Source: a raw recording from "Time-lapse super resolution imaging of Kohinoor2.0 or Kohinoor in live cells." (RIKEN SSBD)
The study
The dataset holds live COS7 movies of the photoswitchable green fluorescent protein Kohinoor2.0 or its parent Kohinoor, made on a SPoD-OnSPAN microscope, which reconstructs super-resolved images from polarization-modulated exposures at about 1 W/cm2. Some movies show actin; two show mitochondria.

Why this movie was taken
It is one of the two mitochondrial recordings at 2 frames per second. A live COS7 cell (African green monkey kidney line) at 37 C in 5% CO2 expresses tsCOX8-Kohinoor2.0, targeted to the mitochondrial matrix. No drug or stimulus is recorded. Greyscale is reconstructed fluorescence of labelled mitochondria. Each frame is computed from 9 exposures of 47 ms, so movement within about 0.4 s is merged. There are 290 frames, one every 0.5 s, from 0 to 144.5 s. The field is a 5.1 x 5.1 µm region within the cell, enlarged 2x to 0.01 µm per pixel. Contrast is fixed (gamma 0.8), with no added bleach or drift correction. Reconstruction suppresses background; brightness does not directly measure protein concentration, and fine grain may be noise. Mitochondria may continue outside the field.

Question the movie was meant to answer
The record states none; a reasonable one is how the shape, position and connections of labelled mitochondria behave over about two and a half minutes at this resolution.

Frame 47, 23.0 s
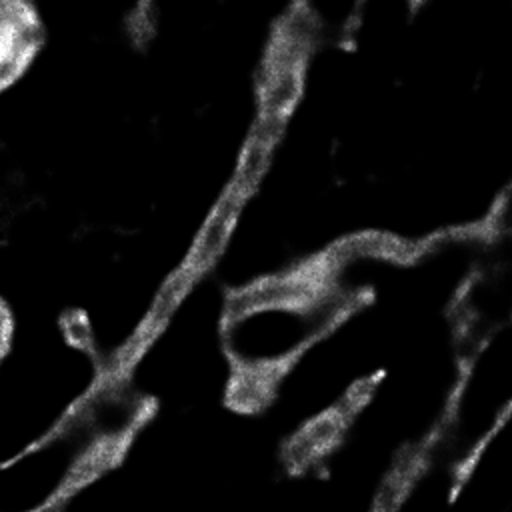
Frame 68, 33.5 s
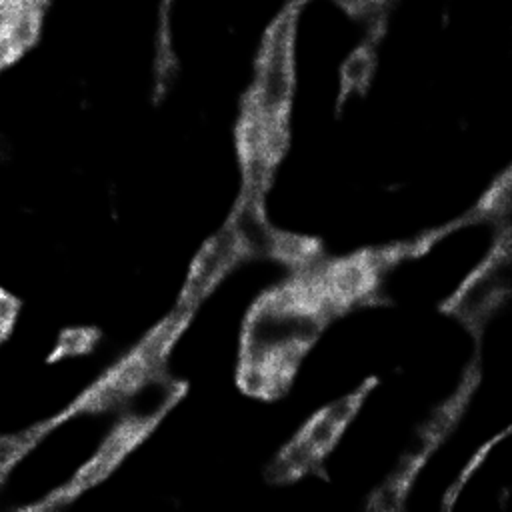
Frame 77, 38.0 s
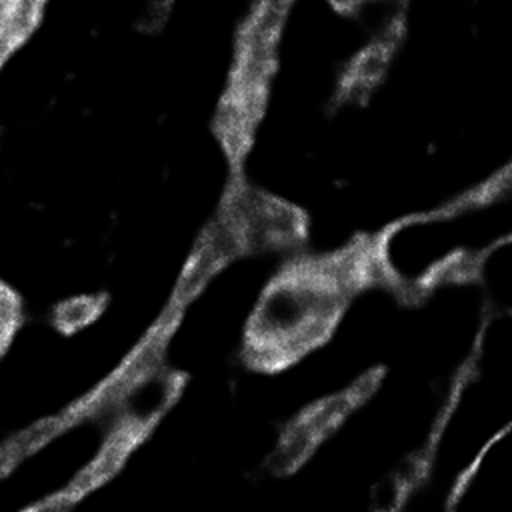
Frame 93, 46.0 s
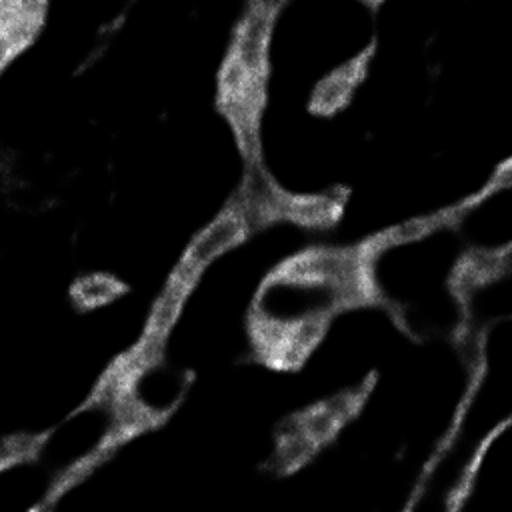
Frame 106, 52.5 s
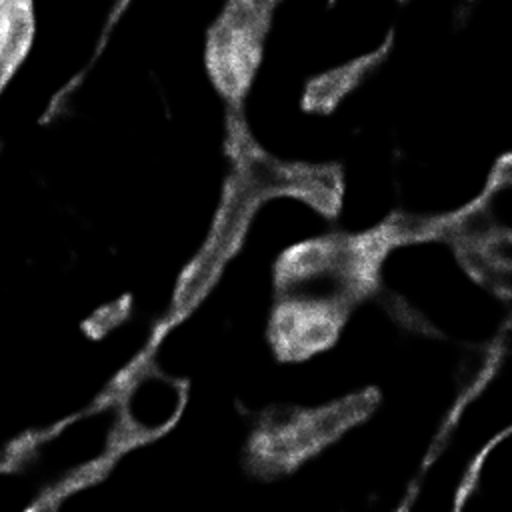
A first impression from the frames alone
The hook may be wrapped around an unseen round object: its space stays round while the rim changes owner and opens. Seen: a small enclosed space beside the lower bridge (about 0.3 to 0.4 µm at 33 to 41 s) becomes nearly circular and about 0.5 µm wide by 53.5 s. It keeps roughly that size and curvature at 58.5, 82.5, 86.5, 99 and 103 s, although the rim is first shared with the long tubule, then open as a C, then a lasso on one mitochondrion after the bridge is lost. The space stays as dark as background. Known: mitochondria can contact or wrap lipid droplets, endolysosomes and ER. Inference: a free loop should flatten or collapse when it opens, so a round hidden cargo could template the hook and explain why it re-closes at the same place. The later oval shape (111 to 129.5 s) and membrane tension or intrinsic curvature are the main counter-arguments.

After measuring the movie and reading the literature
Mitochondrial hook stays curled while its ring gapes
In one hook in one cell, the end of a mitochondrion stayed curled around a dark, roughly half-micrometre space through two openings of its ring, but its size varied and another hook in a second movie also stayed curled while open, so the curl does not show that anything is hidden inside.

First, what could not be tested: whether anything lies inside the hook. The movie has one label and one plane. What follows concerns one hook in one cell, with two openings.

The structure is real. A dark spot appears in a dim bridge between a mitochondrial end and a neighbouring tubule, becomes a clean hole shared by both, passes to the lower mitochondrion alone, opens as a C, closes as a lasso, opens again and re-closes. Its fitted diameter is 0.38 um at 33-41 s, 0.57 at 52-59 s (axis ratio 0.95), then 0.51, 0.49, 0.43, 0.54 and 0.52. About half a micrometre is right; constant and round is not, because from about 92 s it is oval.

The first reader argued that a free loop should relax when opened. Measured on the hook's own arc, it stayed strongly curved in two of two openings, but not at a fixed value: it tightened from 0.53 to 0.45 um the first time and widened from 0.42 to 0.48 the second, each in nine of nine settings. Simulated flatter arcs were recovered, so flattening would have been seen. A stiff mould does not predict a 15% tightening.

Controls weaken the cargo idea further. Another hole in the same movie has the same size, 0.51 um. In the sister movie the one larger hook, about 1.3 um, also keeps its curvature for 10-15 s after opening, and only then unwinds. Staying curled for ten seconds is therefore not diagnostic, unless that hook has contents too. What remains in favour of a soft vesicle is that two mitochondria bounded one near-perfect circle in turn, and that this hook re-closed in place.

The imaging could produce part of this. Nine exposures are merged, and reconstruction suppresses background, so a thin or tilted rim can vanish. A weak signal at the expected rim position in the second gap makes that plausible. It could explain the openings and some size change, but hardly the hole itself.

The source paper (PMC8350982) shows Fig. 4b for fusion and fission; the passages read mention no hook or enclosed organelle. Nearest opened is PMC5670236, with lysosomes trapped within mitochondrial networks. PMC5762872 shows that ring-like mitochondria in uncoupled cells are mostly cups. What is left as new is one hook's time course.

Judgement: persistent curvature is seen; its cause is untested. A curved or cup-shaped end (about 55%) is preferred over hidden cargo (about 30%). Endolysosome, lipid-droplet and ER labels in several planes would decide.

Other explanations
1. Unlabelled round organelle (soft endolysosome or vacuole; lipid droplet less likely) as a template, about 30%. For: arc stays strongly curved in 2 of 2 openings; one space bounded by two mitochondria in turn; a dim matrix web stops at a round edge in frames 166-174; re-closure in place. Against: diameter 0.38-0.58 um by epoch, oval phase, 15% tightening on first opening, 1 of 1 other hook keeping curvature too, dim signal in the centre at 231-244. Motion in z or a soft object could excuse these, but neither was tested.
2. Membrane tension alone rounding a closed hole, about 12%. For: roundest when fully enclosed (0.95). Against: tension should not hold an open C. A rim below detection would rescue it.
3. Reconstruction or projection artefact making the hole, about 3%. Each frame merges 9 exposures and suppresses background, so dim rim or lumen signal can be clipped to zero and apparent opening can be a thin or tilted rim. This could produce the openings and part of the size change; it is unlikely to make a 0.4-0.6 um hole that is followed over about 100 s while moving.

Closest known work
Nearest: PMC5670236 (opened in passages), dual-colour SIM in live U2OS cells; some lysosomes were surrounded and trapped within the mitochondrial network. Same: mitochondria around a round organelle, live. Differs: lysosomes were labelled there; no open-and-close hook or curvature measurement in the passages read. 
PMC5762872 (opened in passages): live imaging with FIB-SEM; most ring mitochondria after CCCP are indented or vase-shaped spheroids, some with ER in the lumen. Same: ring in fluorescence. Differs: uncoupled whole mitochondria, not a tubule-end hook.
PMC6987131 (opened in passages): label-free tomography with SIM in COS-7; dark-vacuole bodies contact mitochondria. Same cell line. Differs: average 1.56 um, about three times larger; no mitochondrial wrapping in the passages read.
PMC10336010 (opened in passages): hypoxic megamitochondria engulf lysosomes in HeLa. Differs: hypoxia, large spherical mitochondria.
PMC8350982 (opened in passages): source paper.
PMC4247758 (not opened; opening seen): mitochondrial spheroids.
Left as new: only the time course of one hook that stays curled through two openings and re-closes after losing its neighbour.

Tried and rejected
First threshold edge replaced by half-maximum edge, because dim web distorted fits. Closed-hole census lost the hook when open, so used only as a rough control. The first late star-hole track drifted and was discarded; a check reseeded it. The early star hole had similar size (0.53 um) but slit-like phases (median axis ratio 0.62), so size alone marks nothing. The a check hook tracker caught the outer tubule when open (0.71 um at frame 196), so its CV of 0.13 is not used. Rim thickness against diameter: r=-0.27, too weak to separate tilt from z motion. Correlation of diameter with rim coverage: -0.40, that is, somewhat larger whole-rim fits when open (0.546 against 0.507 um), although the arc-only fit disagrees for the first opening. Intended positive control: Fig4c hook expected to relax on opening. It did not do so at once (1.05-1.48 um, no steady widening, frames 140-190), so my earlier use of its unwinding as support for cargo is withdrawn. Its fits after frame 190 are unusable. Literature searches in checks found no report of the same event.

